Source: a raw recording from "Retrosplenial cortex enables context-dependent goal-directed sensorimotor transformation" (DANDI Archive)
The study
Thirsty head-fixed mice learn to lick for water after a brief whisker deflection, but only while one of two background noises plays; licking after a tone is always rewarded. The authors ask how context changes cortical activity between sensation and movement.

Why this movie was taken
It is one of many sessions pairing widefield imaging with a blue laser aimed at one cortical site per trial. Awake mouse PB205 probably lacks ChR2 (light-only control); genotype is inferred. jRGECO1a is brighter when neuronal population calcium rises. The panel shows left dorsal cortex through the skull as dF/F (-3.8% black, +11.8% white); anterior right, lateral up, midline along the bottom. Four 5 s trials in brown noise are joined, with jumps at 5, 10 and 15 s. Whisker deflections at 1, 6, 11 and 16 s each start with a 1 s laser, at x/y (%) 16/46, 61/74, 38/60 and 61/17. No lick responses were recorded; other movements are not listed. Approximate atlas positions (%): whisker S1 36/42, whisker S2 34/26, whisker M1/M2 70/81, retrosplenial 43/90. Frames are 0.1 s (five averaged), pixels 27.8 µm, smoothed. Single cells are unresolved; blood volume is uncorrected, laser light can brighten jRGECO1a artefactually, and the top right corner is outside the brain.

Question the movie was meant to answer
Where and when does cortical fluorescence change around whisker deflection with the laser, and does it differ between trials?

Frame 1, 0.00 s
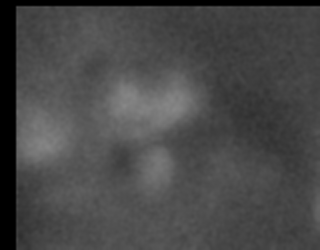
The system is the left dorsal cortex of an awake mouse, where jRGECO1a reports the pooled calcium of many neurons, including their dendrites and axons. In mice generally, a whisker deflection reaches the opposite whisker S1 through brainstem and thalamus, within tens of milliseconds. S1 then excites whisker S2 and whisker motor cortex, and frontal circuits can help turn touch into licking. The experiment probes how far that signal travels in brown noise, with no lick recorded, while a laser lights a different site in each trial. If PB205 lacks ChR2, the light should not drive inhibitory neurons, so these trials show what light alone adds.

One second before the first deflection and laser, the cortex is already active and regionally patterned. Populations in whisker S1 are modestly raised, joined to a second active patch just anterior, probably face or forelimb S1. A separate medial patch may be limb or trunk S1, and a posterior one probably lies in visual cortex. Whisker S2, whisker motor and retrosplenial cortex stand out much less. No stimulus has caused this; spontaneous activity or unlisted whisking and body movement could, with blood volume contributing. Evoked responses must therefore be judged against an uneven, probably shifting baseline.

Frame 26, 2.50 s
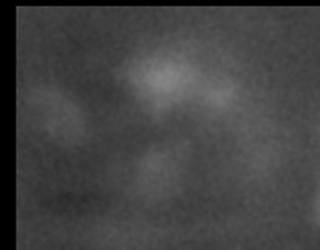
Whisker S1, whisker S2 and the S1 territory just anterior brighten in the 0.1 s frame that contains the deflection, at 1.0 s, and the S2 side peaks at 1.1 s, about 5% above its level before touch. That speed fits touch relayed through thalamus and then shared between these areas. Probable limb or trunk S1, frontal cortex and whisker motor cortex rise with them, so the event is broad, and a similar anterior S1 burst at 0.4 and 0.7–0.8 s, before any stimulus, means that spontaneous activity could also have produced it.

Posterolateral, probably visual, cortex at the laser site is dim at 1.0 s. A compact focus appears there at 1.1 s, stands almost steadily about 4% above its surroundings until 2.0 s, and is nearly gone by 2.4 s. Lit sites step up and decay in the same way in no-touch trials from this mouse and another, so jRGECO1a photoswitching by blue light, which raises fluorescence without calcium (PMC13167472), is the best explanation. A neuronal response to seeing the light could ride on it.

The lateral strip over tongue and jaw S1 and frontal cortex drops by 1.2 s. Trained mice show a brief drop in tongue and jaw cortex after a whisker deflection (PMC8285666), but one trial cannot establish that here. Anterior S1 is lowest at 1.6 s and has rebounded by 1.9–2.0 s.

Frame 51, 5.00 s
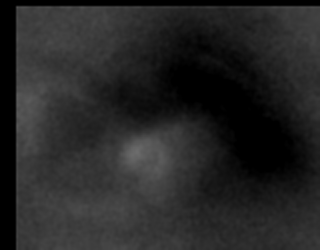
With no further deflection and the laser off, the cortex keeps shifting activity between regions, so these changes probably reflect spontaneous activity or unlisted movement. Lateral S1, just anterior to whisker S1 and S2, is active at 2.5 s. By 2.9 s activity forms a strip over tongue and jaw S1 that reaches frontal cortex, which could be orofacial sensory and motor areas working together; at 3.5 s its S1 end brightens. Visual cortex dips at 3.3 s and recovers by 3.8 s, just after posteromedial cortex peaks.

A broad patch just anterior to whisker S1 is active by 4.0–4.1 s. It then settles over whisker S1 by 4.2 s and is still raised, smaller and more medial, at 4.5–4.6 s. Coming three seconds after the deflection, this fits self-generated whisking, or a spontaneous wave moving back through S1, better than a delayed touch response. Rises near the former laser site at 2.8–2.9 and 4.5 s stand less than 1% above their surroundings, against about 4% under the light, so neurons there are active but make no comparable focus.

The 5.0 s frame begins another trial, so its dark lateral S1-to-frontal strip is a different starting state, perhaps reduced drive or more blood, and not sudden silencing.

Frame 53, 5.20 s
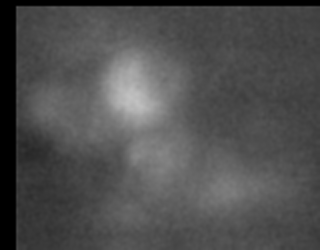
Whisker sensory and motor areas switch on together about 0.8 s before the deflection, with the laser off, so neither the scheduled touch nor photoactivation explains it. Neurons at the whisker S1-S2 border rise weakly by 5.1 s, and by 5.2 s a strong patch spans both areas. A weaker focus has by then appeared in whisker motor cortex. This order fits sensory cortex recruiting motor cortex through its known projections, but shared input from thalamus or a whisking-related command could do the same, and 0.1 s sampling cannot separate them. A self-generated whisk or incidental touch is the likeliest trigger; a purely spontaneous event remains possible.

The dark lateral S1-to-frontal strip meanwhile recovers within 0.2 s. That is faster than blood volume usually changes, so returning neuronal drive is more likely than the extra blood suggested earlier. The medial, probably limb or trunk, patch simply persists. Whisker circuits therefore approach the deflection already active, which could mask or reduce its response.

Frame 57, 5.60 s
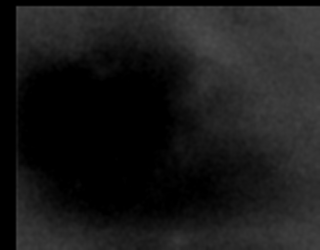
Sensory cortex passes from a brief, moving burst of activity into a deep, widespread trough, still before the deflection and with the laser off. Whisker S1 and S2 decline from 5.3 s and whisker motor cortex fades by 5.4 s, while medial, probably limb or trunk, S1 peaks at 5.3–5.4 s. Such staggered activity fits a spreading spontaneous wave or a movement that engages whiskers and then body.

By 5.5 s posterior cortex dips, and by 5.6 s the trough covers most of S1 and neighbouring posterior areas, with a weaker arm reaching whisker motor cortex. Shared loss of thalamic or cortical drive, perhaps a down-state-like pause, could do this as calcium is cleared. The midline and anterolateral cortex are less affected, which argues against uniform dimming. Yet the final plunge is fast for jRGECO1a decay, so brain motion or another optical change may contribute, and blood volume alone seems too slow.

My earlier expectation that whisker circuits would meet the deflection already active now looks wrong, unless they recover by 6 s.

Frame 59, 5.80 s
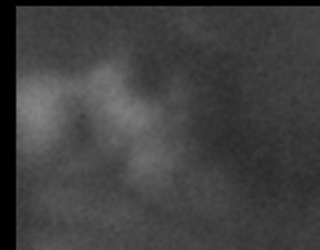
Sensory cortex rebounds almost at once. By 5.7 s S1 and posterior areas have refilled, and by 5.8 s activity stands above the surroundings in three places: posterolateral, probably visual, cortex; a band across whisker S2 and S1; and medial, probably limb or trunk, S1. The deflection and laser are still 0.2 s away, so renewed thalamic and cortical drive during an unlisted movement, or a spontaneous wave, probably explains this. Whisker motor cortex shows no clear matching rise, unlike the 5.2 s burst.

Anterior lateral S1 and frontal cortex instead dip at 5.7 s and partly recover by 5.8 s. This forward shift fits a travelling drop in drive. In dendritic spines jRGECO1a's signal decays with a time constant of about 0.3 s (PMC6422079), so a drop and refilling within 0.2 s is hard to explain by neurons alone. Yet the trough kept smooth edges and no vessel or midline marks sharpened in it, so brain motion has little direct support either, and its true depth is unknown because it fell below the display range. The cause stays open. Whisker S1 and S2 could, after all, meet the deflection already active.

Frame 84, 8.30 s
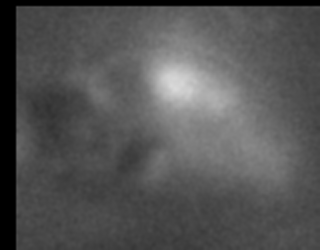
Sensory cortex loses its activity just as touch arrives: S1 sinks by 6.0 s while the lateral, probably orofacial, strip rises, so my 5.8 s expectation fails. With the laser on, a compact focus emerges beside whisker motor cortex at 6.1 s. From 6.2 to 7.0 s it stays about 2.5% above its surroundings, and it has faded by 7.3 s. Having moved with the laser and behaved like lit sites in no-touch trials, it is best explained by jRGECO1a photoswitching, which hides any touch response in whisker motor cortex.

A separate population in S1 anterior to whisker S1 activates 0.2–0.3 s after touch: faint at 6.2 s, strong at 6.3 s. Activity then spreads to probable limb or trunk S1 and frontal cortex, peaks at 6.5 s and retreats by 6.7 s with the laser still on. Steady light would not do that, so neurons must add to it, driven by touch, movement or both. Whisker S1 and S2 rise only slightly at 6.2 s and are low by 6.7 s.

The strip and its S1 end activate at 7.5 s, fade at 7.7 s and return by 7.9 s. Whisker S1 and visual cortex become active together at 8.0–8.2 s, and the anterior S1 end brightens strongly by 8.3 s. Because the strip was also up at 6.0 s, orofacial movement or spontaneous activity fits better than a delayed response to touch.

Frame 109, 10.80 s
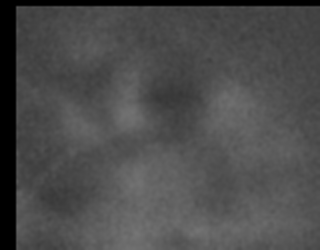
With the laser off and no deflection, activity passes back and forth between lateral anterior S1, medial S1 and posterior cortex. At 8.7 s the probable orofacial strip to frontal cortex is still active while posterior and medial sensory areas sink. By 9.0–9.1 s a compact focus appears in probable limb or trunk S1, and at 9.2 s S1 just anterior to whisker S1 bursts strongly. By 9.6 s posterior, probably visual, cortex is strongly active, and by 9.8 s the strip has returned with a bright S1 end. Changing movement or arousal could switch these circuits in turn, though spontaneous waves remain possible. The posterior rise shows that neurons there can be strongly active without light. It is broad, however, and stands only about 1% above its surroundings at the first laser site, so it leaves my photoactivation reading of the first trial intact.

The 10.0 s frame begins the third trial, with dark S1 beside an active lateral strip. This strip precedes any deflection in its trial, so a delayed post-touch explanation looks weaker still. By 10.4 s lateral cortex quiets as medial S1 and midline areas, probably including retrosplenial cortex, activate broadly. Most of this fades by 10.8 s, leaving whisker S1 only modestly raised, a calmer baseline for the coming deflection.

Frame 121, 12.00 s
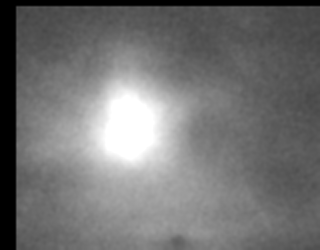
The tissue beside posteromedial whisker S1, at the third laser site, brightens abruptly after light and touch begin together: it is quiet at 11.0 s, bright at 11.1 s and intense by 11.2 s. The focus has followed the laser to a third location and holds about 3–4% above its surroundings through 11.8 s, so jRGECO1a photoactivation is the leading explanation. Its centre is slightly lateral to the listed site, but so were the two earlier foci, so the offset does not point to touch-evoked calcium; such calcium could still be hidden beneath the glow.

A weaker rise toward S2, anterior S1 and posterior cortex at 11.1–11.2 s has largely receded by 11.4 s, while lateral anterior S1 and posteromedial cortex dip. That brief phase fits touch spreading locally, followed by inhibition or lost drive. Whisker motor cortex shows no clear early response.

Whisker S1, anterior S1 and midline areas swell briefly at 11.7 s. At 12.0 s, as the laser is due to end, the focus exceeds the display range and limb or trunk S1, posterior and medial cortex brighten too. Steady photoactivation does not predict this surge, and laser offset brought none in the first two trials, so a movement-related or spontaneous neuronal burst probably adds to it.

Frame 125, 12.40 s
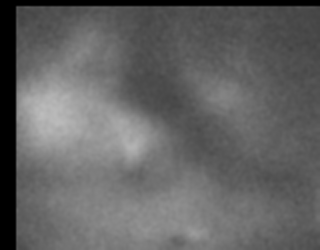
With the laser due off, the cortex loses its local surge and returns to moving regional activity. The focus beside whisker S1 stays intense at 12.1 s while medial cortex, including the retrosplenial area, brightens, then drops sharply by 12.2 s. The light-linked glow at the earlier sites also lasted about 0.1 s past the nominal pulse and then decayed with a time constant of 0.1–0.2 s, so fading photoactivation fits this drop, with a neuronal burst ending at the same moment. The weak remnant at 12.4 s, close to the listed site, could be the last of that glow or slowly clearing calcium.

Posterolateral, probably visual, cortex strengthens by 12.3–12.4 s without light at that site, so neurons there are probably active. A weaker patch in anterior S1 appears at 12.2 s, fades, and one lies farther forward, over tongue and jaw S1, by 12.4 s, leaving a low band just anterior to whisker S1. A travelling wave followed by inhibition fits, but so do separate movement-related activations. Whisker motor cortex shows no distinct focus, so this activity shows no clear progression from touch to motor output.

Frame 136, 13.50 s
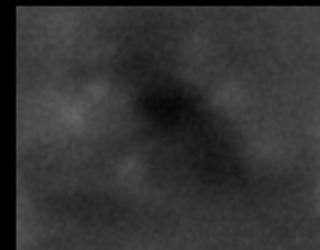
Whisker S1 and its neighbours alternate between strong activation and deep quiet, about two seconds after the deflection and with the laser due off, so a direct touch response is unlikely. At 12.6 s limb or trunk S1 is active beside a smaller whisker S1 focus; by 12.8 s only a narrow whisker S1 band remains while visual cortex is low. By 13.0 s whisker S1 exceeds the display range, with visual and posteromedial cortex also bright. Most activity fades by 13.3 s, leaving separate foci in visual cortex and anterolateral to whisker S1, followed by a dark band from lateral S1 toward frontal cortex at 13.5 s.

A slow rhythm of recurrent or thalamic excitation followed by inhibition could do this, as could movement bouts. Whisker S1 falls from above 10% to about 2% in 0.3 s with no light, so rapid falls in this cortex need not be optical. That does not undo the photoactivation reading at the laser site, which rests on its tie to the pulse and the lit place. Whisker motor cortex again shows no distinct focus.

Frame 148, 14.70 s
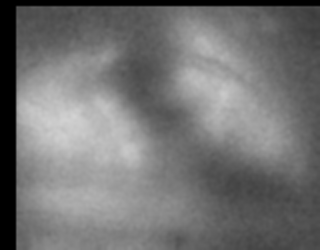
Orofacial and posterior cortical networks become active out of step, over three seconds after touch and with the laser due off, so movement or spontaneous activity is the likelier drive. Sensory cortex stays mostly quiet until, at 14.0–14.1 s, a compact focus appears in S1 just anterior to whisker S1 and S2, perhaps a face representation; it is gone by 14.3 s.

Whisker S1 and medial cortex sink in steps from 14.3 s, and by 14.5 s they and visual cortex lie below the display range while the lateral strip reaching frontal cortex activates. By 14.7 s the strip persists and posterior cortex has rebounded strongly, leaving a dim band between them that reaches whisker motor cortex. Withdrawal and return of thalamic drive could produce this. The fall is spread over about 0.3 s, its edges are smooth and the strip stays bright beside it, so brain motion is not needed to explain it, although an optical contribution cannot be excluded. The strip's timing, unlike that after the first deflection, further weakens a post-touch link.

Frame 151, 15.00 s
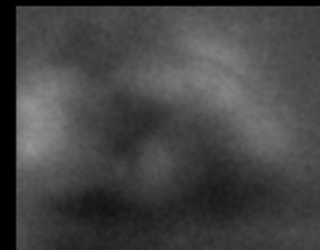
Excitation in both networks now winds down, and the lateral strip and posterior cortex fade on slightly different schedules. The probable orofacial strip stays active through 14.8 s, then drops sharply by 14.9 s, while posterior activity shrinks steadily toward the posterolateral, probably visual, edge. The quiet band between them deepens along the anterior side of whisker S1 and reaches whisker motor cortex. Local inhibition or lost thalamic drive could produce this, although the strip's drop within 0.1 s may include an optical part.

A compact focus persists to 14.9 s almost exactly on the third laser site, nearly three seconds after the light ended. Since medial cortex was below the display range at 14.5 s, residual photoactivation is unlikely, so neurons there, perhaps in trunk or limb S1, probably produce it, unless a clearer optical window simply shows them better. It stands only about a third as far above its surroundings as the focus under light and follows no pulse, so my photoactivation reading at 12.0 s still holds.

The 15.0 s frame opens the fourth trial, with only modest visual and lateral-strip activity, and with medial posterior and whisker motor cortex low.

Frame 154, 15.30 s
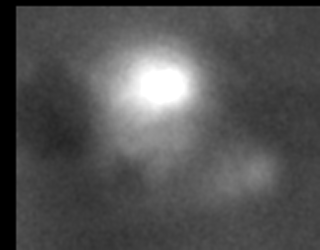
A population in S1 just anterior to whisker S1 and S2 fires up strongly about 0.7 s before touch and laser, so neither explains it. A faint rise near the S1-S2 border at 15.1 s becomes a strong patch by 15.2 s and, by 15.3 s, a focus above the display range with its peak shifted forward. Neighbouring rostral whisker or face territories could be recruited in turn through local excitation, as a self-generated whisk or facial movement engages them.

Frontal cortex joins in: a weak focus just anterolateral to the listed whisker motor site emerges by 15.2 s and strengthens by 15.3 s, where activity had been low. As at 5.2 s, S1-to-motor projections could recruit it, but shared thalamic or movement-related input fits equally. A similar time before touch hints at anticipation, but the third trial was calmer and spontaneous waves remain possible.

Meanwhile, the lateral strip fades by 15.1 s, limb or trunk S1 rises briefly, and visual cortex dips by 15.3 s, so drive shifts between networks rather than rising globally.

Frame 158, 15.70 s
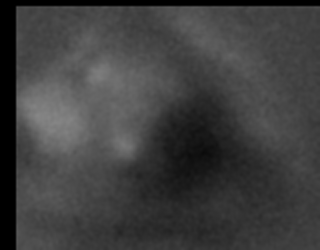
The coupled S1-frontal burst ends, and drive shifts to posterior cortex, still before touch and light. S1 anterior to whisker S1 and the frontal focus stay active through 15.5 s, then decline together by 15.6 s, S1 abruptly and the frontal focus to near background. This shared ending strengthens the case for linked populations, through S1-to-motor projections or a common movement-related input.

Visual and posteromedial cortex plunge at 15.4 s while the burst holds, so uniform dimming is unlikely. As they recover, a trough opens between S1 and frontal cortex by 15.6 s and deepens by 15.7 s toward whisker motor cortex. A similar posterior-then-anterior order at 5.6–5.7 s hints at a travelling loss of drive or inhibition, although S1's fall outpaces usual jRGECO1a decay, so an optical contribution remains possible.

A small focus near the third laser site persists to 15.7 s without light. It is less than half as strong, relative to its surroundings, as the focus under light, so it probably marks an active local population and not leftover photoactivation. Whisker motor cortex thus nears touch from a low baseline.

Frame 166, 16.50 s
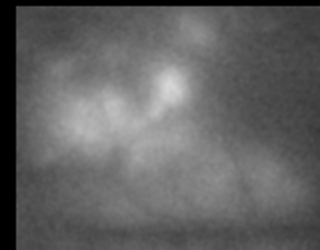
Sensory cortex now gives the clearest candidate touch response of the four trials, from a low starting state. Posterior cortex and whisker S1 sink between 15.8 and 16.0 s while the lateral-to-frontal strip strengthens. Once touch and laser begin, a compact focus appears just anterior to whisker S1 at 16.1 s and strengthens by 16.2 s, when a faint arm reaches toward whisker motor cortex. The focus lies well away from the laser, so thalamic touch input is plausible and local photoactivation unlikely, although rebound from the trough or a self-generated whisk remains possible.

The strip over tongue and jaw S1 and frontal cortex, active at touch, then falls below its surroundings by 16.3–16.4 s, as it did after the first deflection. Trained mice show such a brief drop after a whisker deflection (PMC8285666), but the strip also swings unprompted here. By 16.4 s activity centres on whisker S1 and extends into probable limb or trunk S1, and at 16.5 s posterior, anterior S1 and frontal populations brighten broadly. This later phase fits cortical spread or movement better than touch alone.

A compact lateral patch at the laser site remains as the strip fades. The strip was active there before the light, but the patch outlasting it fits photoactivation added on top.

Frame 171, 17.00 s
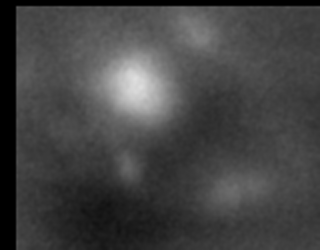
Whisker sensory and motor areas now activate together, 0.8–1.0 s after touch and too late for its direct volley. Whisker S1 begins to brighten by 16.8 s, and by 17.0 s a strong focus spans whisker S1 and the edge of S2. A weaker focus emerges at whisker motor cortex by 16.9 s. As at 5.2 s, S1-to-motor projections or a shared whisking-related input could link them. Because so strong a focus arises this late, my 16.1 s touch candidate looks less specific.

This burst follows a shift in drive. S1 anterior to whisker S1 stays active to 16.6 s, then drops by 16.7 s as posterior, probably visual, cortex surges. That surge retreats by 17.0 s while posteromedial cortex, including the retrosplenial area, darkens, so inhibition or lost thalamic drive may follow. The abrupt falls may be partly optical.

The lateral patch at the laser site stays about 2% above its surroundings through these swings, as steady photoactivation should and shared neuronal drive would not.

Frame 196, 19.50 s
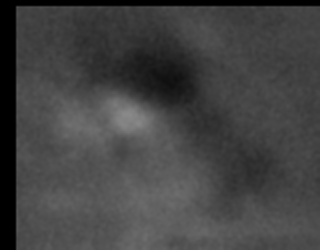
With the laser off and the touch over, the S1-motor pairing first peaks and then gives way to shifting sensory activity. S1 anterior to whisker S1 exceeds 10% at 17.2 s with a clear frontal focus beside whisker motor cortex, and both have faded by 17.4 s, so a whisk or a spontaneous burst outlasts the stimulus. By 17.8 s a strong band joins the S2 edge, whisker S1 and probable limb or trunk S1. The lateral-to-frontal strip is dark from 17.5 to 17.8 s and again around 18.1–18.2 s, with partial recovery between, which suits changing drive better than slow blood volume alone.

Visual cortex is low at 17.4 and 18.2 s, then active by 18.7 s as whisker S1 sinks. The strip and its S1 end return at 18.9 s and again at 19.2–19.4 s, when whisker S1 falls deeply; a posteromedial whisker S1 focus returns by 19.5 s.

The lateral patch stops standing out by 17.1–17.2 s, before the surrounding strip dips, so it ends with the light and photoactivation explains it well. A small medial focus near the third laser site persists without light to 19.1 s, but its peak shifts by about half a millimetre, which fits changing limb or trunk populations better than one fixed optical window.

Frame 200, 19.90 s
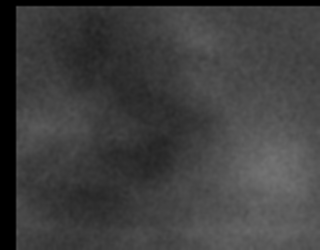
More than three seconds after touch, with the laser off, activity in sensory cortex seems to travel forward and then die away, so a spontaneous wave or self-generated facial movement is the likeliest source. The whisker S1 focus holds through 19.6 s while probable limb or trunk S1 activates toward the midline. By 19.7 s the focus lies just anterior to whisker S1, in territory that was deeply dim at 19.5 s. Local excitation could recruit this neighbour, as could shared thalamic input.

By 19.8 s only a remnant survives beside a trough reaching medial S1, while visual cortex is modestly raised. Inhibition or lost drive may follow the wave, but this fall outpaces usual jRGECO1a decay, so it may be partly optical. By 19.9 s the trough is shallower, visual cortex fades, and frontal cortex anterolateral to whisker motor cortex, dark at 19.6 s, is modestly raised.

Such unprompted swings rival the changes around touch. S1 anterior to whisker S1 did rise by about 3–6% within 0.3 s of every deflection, but random moments in these trials show an equally consistent rise about one time in twenty, so an evoked response is suggested and not established.

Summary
Left dorsal cortex in this awake mouse works as linked sensory, motor and frontal networks whose population calcium keeps shifting. Each lit site gained a compact glow that tracked the laser: posterior cortex (1.1–2.0 s), beside whisker motor cortex (6.1–7.0 s), beside whisker S1 (11.1–12.1 s) and a lateral patch (to 17.0 s, gone by 17.1–17.2 s). The first two stood 4% and 2.5% above their surroundings, barely changing while neighbouring activity swung, and decayed with time constants of 0.1–0.2 s. Lit sites do the same in no-touch trials, so jRGECO1a photoactivation, known under blue light (PMC13167472), explains the glow; neuronal activity overlaps it. Touch-related candidates were brief and variable: a whisker S1–S2 and anterior S1 rise (1.0–1.1 s), anterior S1 (6.3 s), a weak spread (11.1–11.2 s) and a focus anterior to whisker S1 (16.1–16.2 s). Equally strong activity arose without touch or light, including S1 at 9.2, 13.0 and 15.3 s and paired whisker sensory and motor areas at 5.2 s. Widespread troughs (5.6, 14.5 s) showed no sharpened vessel or midline marks, so motion has little support, but their cause is open. Unlisted movement, arousal or spontaneous waves probably dominate.

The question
Partly. A local glow rises at the lit site within about 0.1 s of laser onset in the first three trials and differs in place between trials because it follows the laser. In the fourth it adds to a strip that was already active, and its end at 17.1–17.2 s, before the strip dipped, separates the two. Touch effects remain unresolved. S1 anterior to whisker S1 rose about 3–6% within 0.3 s of all four deflections, but equally consistent rises occur at random moments about one time in twenty, and listed whisker S1 and motor cortex were not consistent. The orofacial strip dipped after touch at 1.2 and 16.3–16.4 s, as reported in trained mice (PMC8285666), but it also dips unprompted. Bursts at 5.2 and 15.3 s, before touch, show how uneven baselines can hide or mimic responses. Four single trials, each with a different laser site and without no-laser or no-touch comparisons, cannot separate touch from movement. With no licks and only brown noise, context and choice are untested.

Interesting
1. Whisker S1 or its anterior neighbour activated with whisker motor or nearby frontal cortex before touch (5.2, 15.2–15.5 s) and late after it (16.9–17.2 s); outside the laser periods whisker S1 and motor signals correlated at about 0.6. Self-generated whisking could engage both through S1-to-motor projections or shared drive. I am moderately sure of the pairing, unsure of the cause. Whisker video, faster imaging and silencing S1 would test it.

2. The strip over tongue and jaw S1 and frontal cortex runs on its own schedule: high while posterior cortex was low at 8.7 and 14.5 s, high with it at 14.7 s, and dark at 17.5–17.8 s. Outside the laser periods its overall correlation with visual and retrosplenial cortex was near zero, so the two networks look largely independent and not opposed. Orofacial movement could drive the strip. Confidence is low to moderate. Correlating many trials with face video and pupil size, after blood correction, would test it.

3. A small focus near the third laser site recurred without light (9.6–9.8 s, before that site was lit in this clip; 14.9, 15.7 s, to 19.1 s), less than half as strong against its surroundings as under light. Its peak shifted by about half a millimetre, so changing local populations fit better than one fixed optical window. I am confident it recurs, not of its origin. Vessel maps, calcium-independent reflectance and two-photon imaging would distinguish these.

